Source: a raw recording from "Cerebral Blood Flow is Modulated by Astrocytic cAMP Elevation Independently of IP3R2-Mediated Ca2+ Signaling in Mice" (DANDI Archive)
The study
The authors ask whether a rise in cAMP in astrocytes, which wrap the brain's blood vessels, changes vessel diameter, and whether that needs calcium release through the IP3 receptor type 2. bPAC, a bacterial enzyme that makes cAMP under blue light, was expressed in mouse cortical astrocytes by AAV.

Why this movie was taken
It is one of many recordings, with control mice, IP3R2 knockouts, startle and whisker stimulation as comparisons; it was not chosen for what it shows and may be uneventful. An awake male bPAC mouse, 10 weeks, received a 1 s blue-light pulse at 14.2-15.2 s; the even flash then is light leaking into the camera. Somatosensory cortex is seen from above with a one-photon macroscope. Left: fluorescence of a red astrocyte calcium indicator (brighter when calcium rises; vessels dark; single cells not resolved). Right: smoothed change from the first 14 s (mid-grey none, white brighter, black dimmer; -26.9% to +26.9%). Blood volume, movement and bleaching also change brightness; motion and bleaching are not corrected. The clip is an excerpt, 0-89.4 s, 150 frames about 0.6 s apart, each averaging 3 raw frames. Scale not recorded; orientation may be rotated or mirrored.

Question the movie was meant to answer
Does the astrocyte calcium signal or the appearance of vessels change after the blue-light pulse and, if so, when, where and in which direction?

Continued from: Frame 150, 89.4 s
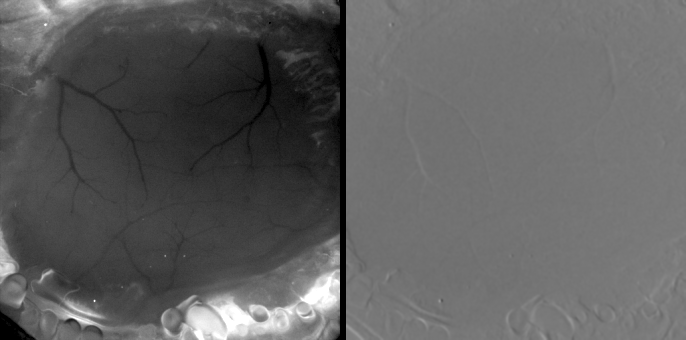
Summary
Astrocytes tile the cortex and wrap its vessels, so their signals can reach both neurons and vascular smooth muscle. bPAC should raise cAMP in these astrocytes under blue light, though nothing here reports cAMP. Their pooled calcium signal stayed near rest until about 10.8 s, then rose to about 3% by 13.2 s, before the pulse. Leaked light hid it during the pulse, when the mouse also moved. At 15.6 s the exposed cortex was about 22% above baseline, most along one flank; the signal probably peaked near 16.2 s (23%) and had mostly cleared by 21 s, presumably as pumps removed calcium, perhaps with added blood absorption. Smaller brightenings followed at 30-34 s (5%), 55-57 s (3%) and 69-73 s (2%), and the cortex ended about 2.5% below baseline. The brain stayed about half a pixel displaced after the pulse, which explains the paired edges on vessels. Because that displacement was steady, later lightening and darkening along whole vessels points to changing blood content or small focus changes.

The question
The movie answers this partly. After the pulse, the astrocyte calcium signal very probably rose across the exposed cortex, about twice as much along one flank as on the opposite side (15.6-16.8 s), then returned near baseline by about 21-22.8 s. The pre-pulse rise was too small to explain it. Another awake recording from this mouse rose to 33% from a flat baseline, and an anaesthetised one rose without movement, which favours a contribution from bPAC. However, a control mouse also rose by about 10 points after the same flash, and some red indicators brighten directly under blue light (PMC13167472), so cAMP's share is unresolved, and IP3R2 is not tested here. For vessels, the broad oblique vessel stayed darker than at rest to about 23-27 s, outlasting the tissue signal, with smaller effects in the flank branches until about 21 s. This suggests a brief increase in blood, but no lumen visibly changes width, and changes of a few percent cannot be excluded or established.

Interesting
1. The same flank responded most after the pulse in this and two other recordings from this mouse, one under anaesthesia, whereas the small later rises were much more even and the one near 70 s had no clear gradient. I am confident in the pattern, unsure of its cause. Stronger bPAC expression or blue light there would favour only the pulse response; a more sensitive indicator should favour all rises. Mapping both proteins and the light would test it.

2. After 24 s, the broad oblique vessel repeatedly paled about 1 s before the tissue brightened, and the flank branches paled with it. The small brightenings may therefore be partly blood leaving the field rather than astrocyte calcium, perhaps with arousal; in other work, locomotion first lowers haemoglobin in large draining veins (PMC11931294). I hold this with moderate confidence, because focus could contribute. Haemoglobin imaging with pupil and locomotion recording would test it.

3. The signal fell within about 5 s of its peak, although cAMP may have lasted longer; bPAC-driven cAMP currents in neurons take about 10 s to halve (PMC8522238). Astrocyte calcium might respond to the rise in cAMP rather than its level, or stores might limit release; blood absorption may exaggerate the speed. I hold this with low confidence. Imaging cAMP and calcium together, with haemoglobin correction and repeated pulses of different lengths, would test it.

